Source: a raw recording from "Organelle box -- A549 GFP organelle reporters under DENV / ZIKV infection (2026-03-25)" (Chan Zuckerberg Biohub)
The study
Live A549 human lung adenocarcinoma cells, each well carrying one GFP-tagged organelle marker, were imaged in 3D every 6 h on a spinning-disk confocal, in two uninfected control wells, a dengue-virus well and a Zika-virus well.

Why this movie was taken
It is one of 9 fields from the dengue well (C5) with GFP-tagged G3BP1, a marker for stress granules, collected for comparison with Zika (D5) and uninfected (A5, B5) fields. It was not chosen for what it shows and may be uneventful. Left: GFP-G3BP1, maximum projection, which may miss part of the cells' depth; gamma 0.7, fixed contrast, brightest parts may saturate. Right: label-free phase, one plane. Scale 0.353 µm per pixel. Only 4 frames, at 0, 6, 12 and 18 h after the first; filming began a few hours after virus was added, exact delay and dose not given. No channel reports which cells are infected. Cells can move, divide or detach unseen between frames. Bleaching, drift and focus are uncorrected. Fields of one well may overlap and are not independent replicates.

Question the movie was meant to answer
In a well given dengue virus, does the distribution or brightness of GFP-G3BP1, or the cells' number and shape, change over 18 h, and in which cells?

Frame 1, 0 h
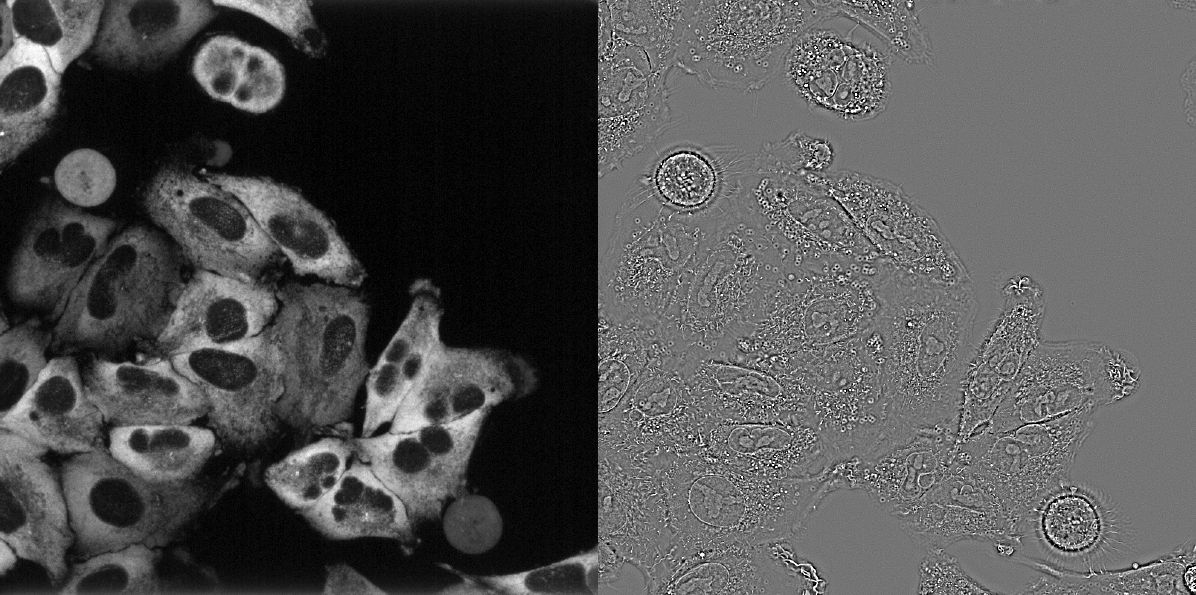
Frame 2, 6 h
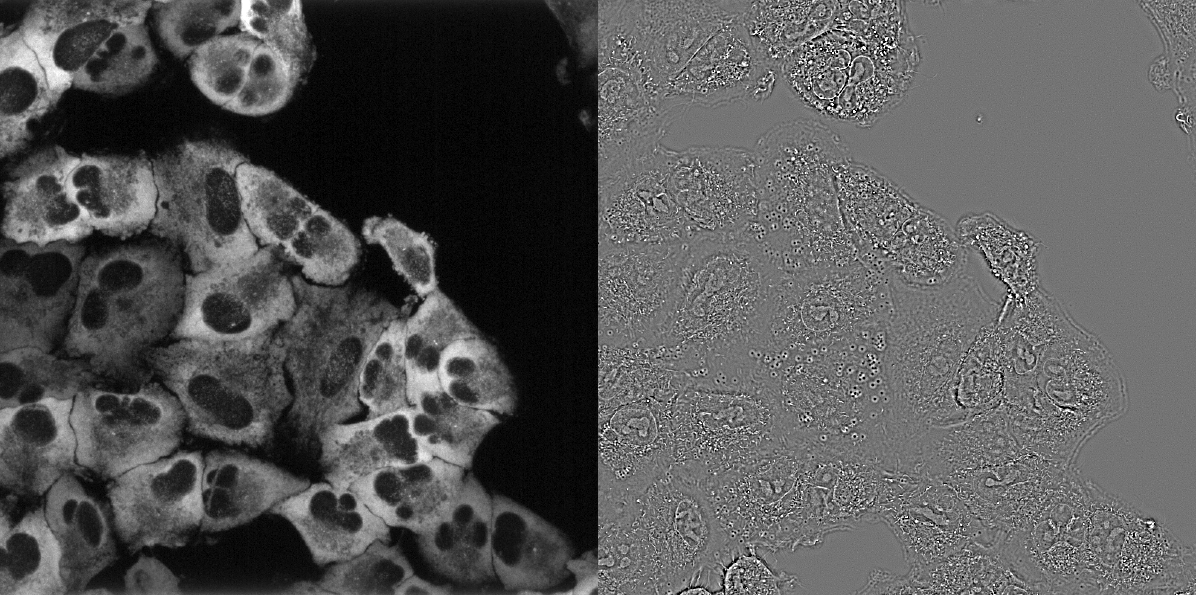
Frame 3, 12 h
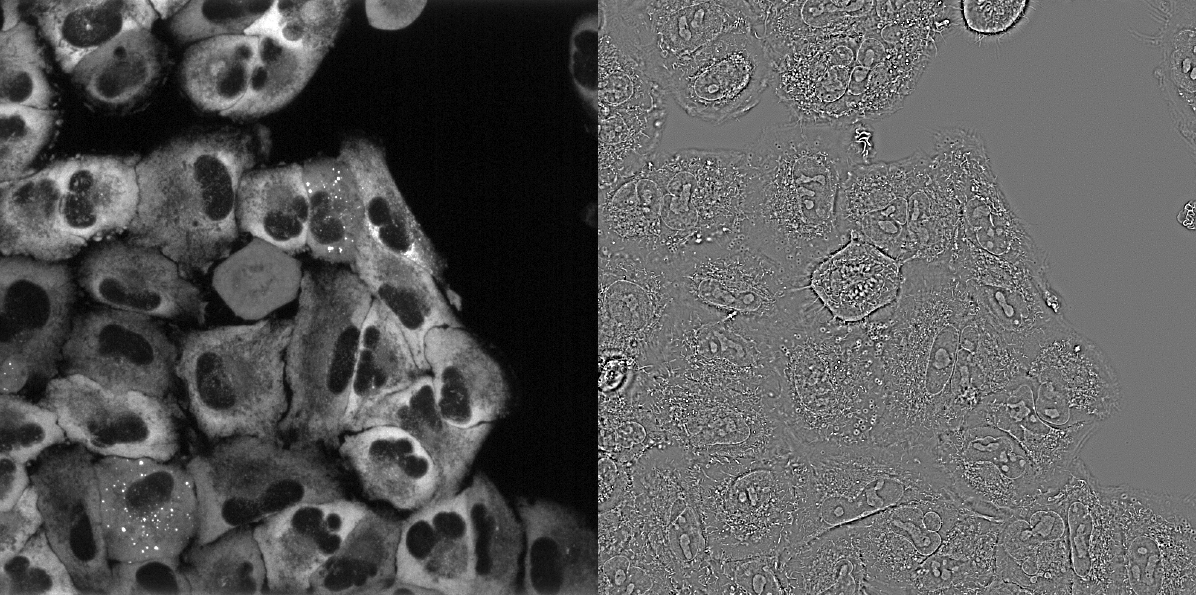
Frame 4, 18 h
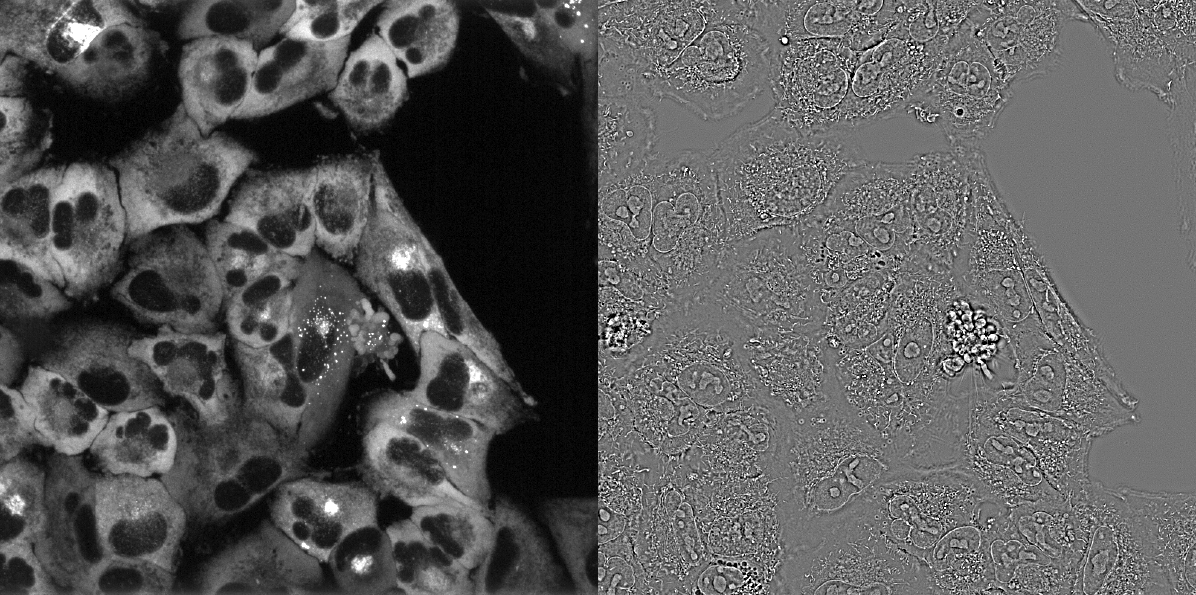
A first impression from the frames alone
Dispersed G3BP1 looks smoother in cells that form puncta. Seen: cytoplasm between the puncta looks even and almost textureless, while most neighbours without puncta have a mottled or fibrous texture. The large central cell is probably its own control: it was mottled at 0-12 h and looks smooth at 18 h, although it was dim throughout. Inference: the change may reach the whole cytoplasm, for example loss of mRNA- or ribosome-bound G3BP1 patterning after polysome collapse or RNase L cleavage, or rearrangement of the ER and organelles that normally exclude G3BP1. If real, smoothing could mark responding cells before or after puncta are present. The notes followed puncta and mean brightness, not texture.

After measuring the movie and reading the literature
Some cells with G3BP1 dots look smoother between
In some virus-exposed lung cells that gather the stress-granule protein G3BP1 into scattered dots, the rest of that protein looks more even than in cells of equal brightness (7 of 8 measurable dengue-well cells, 5 of them clearly), but the pictures are flattened stacks and the cause was not tested.

The decisive test, texture in raw single planes matched for thickness, cannot be run: only maximum projections exist. The 12 h half of the first reader's claim failed as a group, and no test of mechanism was possible.

In resting A549 cells dispersed G3BP1 is finely mottled. The first reader saw it look even between puncta. I masked puncta, nuclei and edges, and measured fluctuation relative to local brightness. Of the three cells named, one is clearly smooth (C, 18 h: 0.090 to 0.049, 3rd percentile of matched uninfected patches), one equivocal (B, 12 h: 27th percentile), and one not smooth (A, 12 h: 46th, few patches). Field-wide, patches near puncta had 0.66 of matched texture at 18 h, but 0.97 at 12 h.

Across movies, 19 of 44 punctate cell-frames had enough clean area. In dengue, 7 of 8 were below their matched reference and 5 of 8 below its 20th percentile; in Zika 9 of 11 and 5 of 11. Random uninfected discs fell below that line in 22% of 58 cases. Of ten field-times with enough patches, six were significantly smoother, two not different and two rougher. All dengue fields share one well.

The clearest single case is a giant isolated cell in DENV_1: 0.067, 0.074, 0.070, then 0.046 as puncta appeared. It had dimmed earlier without smoothing, and its phase granules stayed. Three other followed cells also fell, but all four were picked by eye and C's identity is inferred. A Zika cell partly regained texture with puncta still present.

Could processing have made this? Possibly in part. Projection fills holes in thick cells, and I matched brightness, not thickness; in DENV_1, near-puncta patches had half the phase texture of their matches. Within the giant cell and C, though, phase did not fall. Whole-frame texture was stable in the main movie and fell slightly in DENV_1. An earlier mask reversed the sign in some bright bins.

Smoothness is not specific, was not seen before puncta, and was not enriched in non-punctate dengue cells; it is not an early marker.

Release of G3BP1 from mRNA or polysomes is a plausible but untested cause. ER remodelling and thickness remain open. Infection is not reported; dotted cells could be bystanders.

The nearest paper opened, PMC10312499, links polysome collapse and G3BP1-dependent condensation to a more fluid cytoplasm. What is left as new is the image association alone. No paper accompanies the data; nine searches, with papers read only in passages, found no report of it.

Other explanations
(1) Cell thickness/shape combined with maximum projection (about 22%). For: patches were matched for brightness, not thickness; round mitotic cells and some flat dim uninfected cells are smooth; near-puncta patches in DENV_1 at 18 h had half the phase texture of their matched patches (0.47), so they come from thinner regions; in other field-times phase was lower, equal or higher (0.76 to 2.02). Against: within the giant cell and C, phase did not fall as GFP smoothed. Not excluded without z planes.

(2) ER or membrane rearrangement (about 22%). For: fine mottle; flaviviruses remodel ER (established knowledge). Thin ER is invisible in phase, so phase cannot exclude it.

(3) Noise, focus or masking artefact, or eye adaptation beside bright dots (about 8%). Against: a dimmer cell should look noisier; neighbours remain mottled; the coarse band falls too. For: the sign depends partly on mask and brightness bin; DENV_1 whole-frame texture fell slightly.

(4) Smooth cells are the ones that form puncta (about 3%). Against: the giant cell, C and E were at percentiles 44-74 before puncta, the binucleate cell at 30-39.

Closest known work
Nearest opened: PMC10312499 (keyword passages). Polysome collapse and mRNA condensation raise mesoscale diffusivity; in U2OS this needs G3BP1/2. Same: cytoplasm-wide change with G3BP1 condensation. Differs: tracer diffusion and drugs; texture of dispersed G3BP1 is not in the passages read. Left as new: only the image-level association between dispersed puncta and a smoother remaining G3BP1 signal in virus-exposed A549 cells.

PMC7008361 (passages): RNase L in A549 gives small G3BP1-positive bodies, with mRNA loss. Differs: dsRNA; counts foci.
PMC8177694 (passages): dengue, RNase L, cell-to-cell heterogeneity; RNA export, not G3BP1.
PMC10830107 (passages): G3BP1 condensates in A549, flaviviruses; foci and viral RNA.
PMC8976915 (passages): G3BP1-type granules in bystander cells; calicivirus.
PMC6613768 (abstract only): Zika alters distribution of stress-granule proteins; could contain related images, not opened.
PMC9058542 (abstract only): RNA loss alters RNP granules.
Papers were read in passages, not whole, so a figure showing smooth diffuse G3BP1 could have been missed.

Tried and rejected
- First metric (SD, milder mask): dengue 18 h same direction (main 0.64, DENV_1 0.53, DENV_3 0.72), but opposite sign in some bright bins, probably from residual puncta; replaced by MAD with a wider mask. The wider mask clips bright fluctuations in all cells alike, but a mask effect is not fully excluded.
- The spot detector also fires in uninfected movies (82-138 small spots per frame), so only patches with 8 or more spots nearby were called punctate.
- Smooth-patch cut-off (SD<0.055): 0.58 punctate against 0.05 at 18 h in the main movie, but 0.11 against 0.11 at 12 h, and 0.115 in uninfected2_1 frame 3: smoothness alone is not specific.
- Smoothing before puncta: not seen at 6 h spacing in the giant cell or C; the binucleate cell fell only slightly (0.081 to 0.075).
- Smoothing as a marker of non-punctate responders: against in dengue (6% of 66 discs); 39% of 18 in Zika, too few.
- Per-cell scoring failed for 25 of 44 punctate cell-frames, including the giant cell and C, which were measured by hand regions instead.

